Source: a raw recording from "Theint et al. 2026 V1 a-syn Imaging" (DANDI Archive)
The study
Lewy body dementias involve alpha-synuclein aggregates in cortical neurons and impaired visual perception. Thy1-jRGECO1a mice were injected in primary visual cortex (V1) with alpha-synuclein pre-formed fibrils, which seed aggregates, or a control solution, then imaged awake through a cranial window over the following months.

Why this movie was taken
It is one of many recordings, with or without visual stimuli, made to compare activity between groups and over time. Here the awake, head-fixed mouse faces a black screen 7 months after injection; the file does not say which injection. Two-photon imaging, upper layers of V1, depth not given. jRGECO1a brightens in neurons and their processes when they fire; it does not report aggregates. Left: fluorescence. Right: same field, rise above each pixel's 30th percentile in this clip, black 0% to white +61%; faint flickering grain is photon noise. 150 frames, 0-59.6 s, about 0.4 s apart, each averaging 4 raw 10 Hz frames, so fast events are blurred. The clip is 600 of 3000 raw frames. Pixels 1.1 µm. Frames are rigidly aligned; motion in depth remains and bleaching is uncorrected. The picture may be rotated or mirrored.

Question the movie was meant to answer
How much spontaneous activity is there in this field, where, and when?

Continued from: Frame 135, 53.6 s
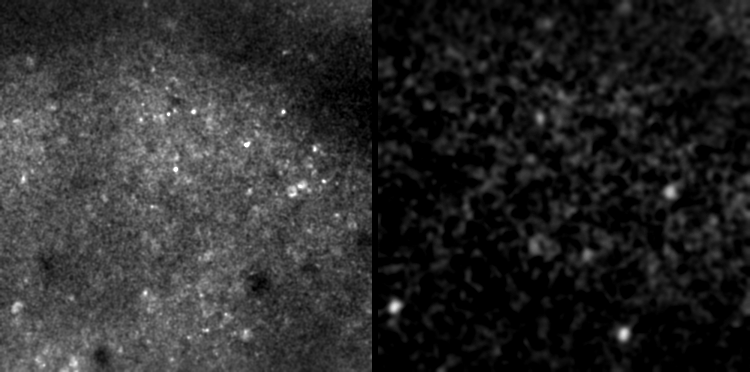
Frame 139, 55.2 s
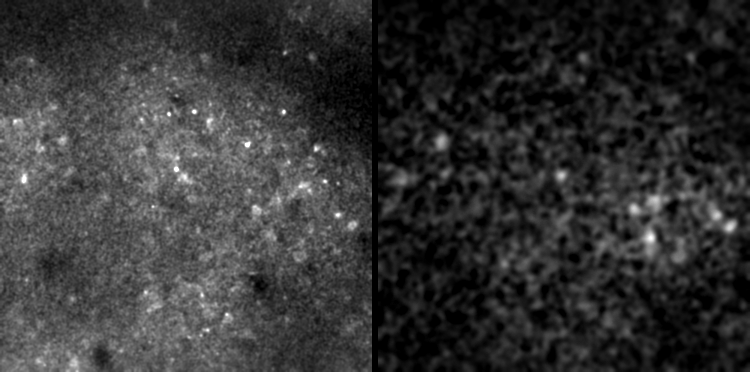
V1 finishes one set of separate bursts, falls briefly quiet, then recruits a local cluster. The soma-sized body beside the side puncta peaks at 54.0 s and leaves only a residue at 54.4 s. The body near the opposite upper corner, last active at 44.0-44.4 s, jumps to the top of the scale at 54.0 s, is still strong at 54.4 s and is faint by 54.8 s, as a sustained burst followed by calcium clearance would produce. The lower side-edge cell keeps about half its rise at 54.0 s and is at baseline from 54.4 s, ending its run of firing.

At 54.8 s only weak sites remain, mainly near the bottom, and the neuropil is about 1% below baseline. By 55.2 s about five sites rise together below and beside the side puncta, with at least two more farther away, as the neuropil brightens to about 6%, most around the cluster. Shared local input could recruit these neighbours along with the dendrites and axons around them. The steady puncta are only slightly weaker than usual, within their normal scatter, so a change of focus cannot be the main cause; whether the rises persist will show how brief the input was.

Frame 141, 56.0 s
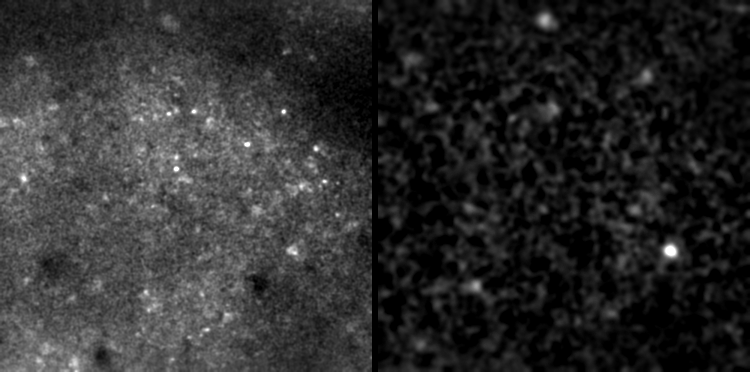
The cluster recruited at 55.2 s breaks up, and firing concentrates in one neighbouring cell. Of its sites, one below the side puncta holds through 55.6 s and keeps about half its rise at 56.0 s, through continued spiking or slower clearance. The rest lose about half or more within one step, as jRGECO1a should after a short burst, so the shared input was probably brief. The neuropil stays about 6% above baseline through 55.6 s before falling.

Just below the cluster, an elongated rise at 55.6 s becomes a compact, soma-sized body at the top of the scale by 56.0 s, clearly bright in the fluorescence. It probably fired a burst or repeated spikes. The elongated shape looks like two adjoining bodies about 10 µm apart: the one that was also active at 26.4 s clears while its neighbour keeps brightening.

A round body in the upper shaded border builds from clear to strong and a distant lower site from faint to clear, while weaker upper sites join. All are higher at 56.0 s although the neuropil has fallen to about 3%, favouring separate firing. The steady puncta are slightly weaker, so a small focus change remains possible.

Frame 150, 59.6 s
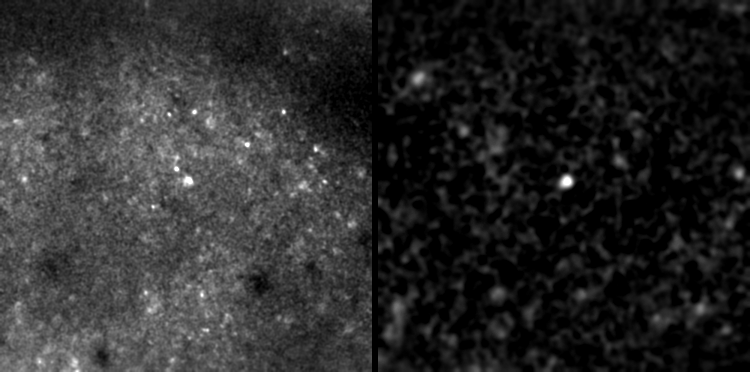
V1 ends the clip with several separate cells firing, some repeatedly. The 56.0 s cell and the border body are near baseline by 56.8 s. A compact body beside a steady central punctum then rises to a strong peak at 57.2 s, is low by 57.6 s, returns weakly at 58.4 and 59.2 s, and reaches the top of the scale by 59.6 s, as repeated bursts would produce. The largest late event is elsewhere: a lower soma-sized body jumps by almost 90% at 58.8 s, holds at 59.2 s and has collapsed by 59.6 s. The soma above the centre also builds to a broad peak at 58.0 s.

Another lower body peaks at 57.2 s and declines over more than a second, slower than clearance alone, so its spiking probably tapered off. An upper-side body rises at 56.8, 58.0-58.4 and 59.2 s with a return to baseline at 58.8 s, again suggesting separate bursts. The steady puncta lose about 10% of their contrast over these last seconds, so the focal plane has probably drifted slightly; the rises come and go much faster than that.

Across this minute, spontaneous activity is sparse in any one cell but scattered over many, and waxes and wanes loosely with the neuropil. This clip cannot reveal any effect of alpha-synuclein.

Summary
Upper-layer V1 neurons fire without patterned visual input. Spikes let calcium in, jRGECO1a brightens, and the signal fades as calcium is cleared, usually within a frame or two. Firing stayed sparse in each cell but was spread over many: on average about five compact sites at a time stood at least 20% above their local baseline, and the set changed within about a second. The active bodies fitted were mostly 9-12 µm across, the size of small somata. Strong single-cell events came at 0.0, 3.6, 12.0, 20.4-21.6, 23.6-24.4, 32.0-32.8, 44.0 and 58.8-59.2 s. Looser groups rose together at 8.8, 19.6, 23.6, 26.0, 36.8 and 55.2 s and broke up within about a second. Near-silence was brief, at 27.6, 34.0, 43.2-43.6 and 49.6 s. The neuropil swung between about 6% below and 8% above its baseline, and more cells fired when it was high. Steady puncta did not follow these swings, so they are probably shared calcium activity rather than movement in depth. A slight focal drift appears only in the last few seconds.

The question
Mostly. Spontaneous activity is present throughout the minute: 0 to 13 sites at once, and roughly 200 places in about 0.17 mm² that rose at least once, nearly half of them only once. These numbers depend on the 20% threshold, at which false detections are about 2%, and 0.4 s averaging merges fast events. Active sites lie in all parts of the field, including the shaded border, with no spreading wave or fixed centre. Most rises last 0.4-0.8 s, a few up to about 2 s. They are not randomly timed: about 2.7 sites were active in the quarter of frames with the lowest neuropil and 6.7 in the quarter with the highest. The clip cannot show any effect of alpha-synuclein.

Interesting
1. Some cells fire again and again while neighbours stay quiet. The lower side-edge cell was active near 1.6, 9.2, 17.2, 20.4, 24.0, 32.0 and 52.0 s, and the soma above the centre at 8.4, 16.4, 20.8, 34.4 and 58.0 s. A ring-like body and an elongated neighbour about 40 µm away rose together at 19.6, 36.0 and 52.4 s. High confidence in the recurrence, low in whether the pair is one cell or two. Test: track registered cells through all 3000 frames, compare intervals and pairings with shuffled times, and trace the pair in a z-stack.

2. Cell recruitment follows the neuropil (r about 0.5, above every time-shifted comparison), and the same link appears in two other spontaneous recordings of this dataset, one from this mouse and one from another. In other V1 work, stimulus-independent neuropil fluctuations are coherent over at least 200 µm (PMC5519560). Arousal or shared recurrent input could drive both; nothing here records either. Moderate confidence that the swings are neuronal. Test: record pupil and locomotion, and add a calcium-insensitive reference fluorophore.

3. Bright puncta 3-6 µm wide stayed steady while soma-sized bodies fired, and at 18.4 s a 10 µm rise surrounded one such punctum. The puncta are probably lysosomal indicator, as found for jRGECO1a elsewhere (PMC4846379), some of it inside active cells. Moderate confidence. Test: take z-stacks, then stain the same tissue for LAMP1, a lysosomal marker, and for nuclei.

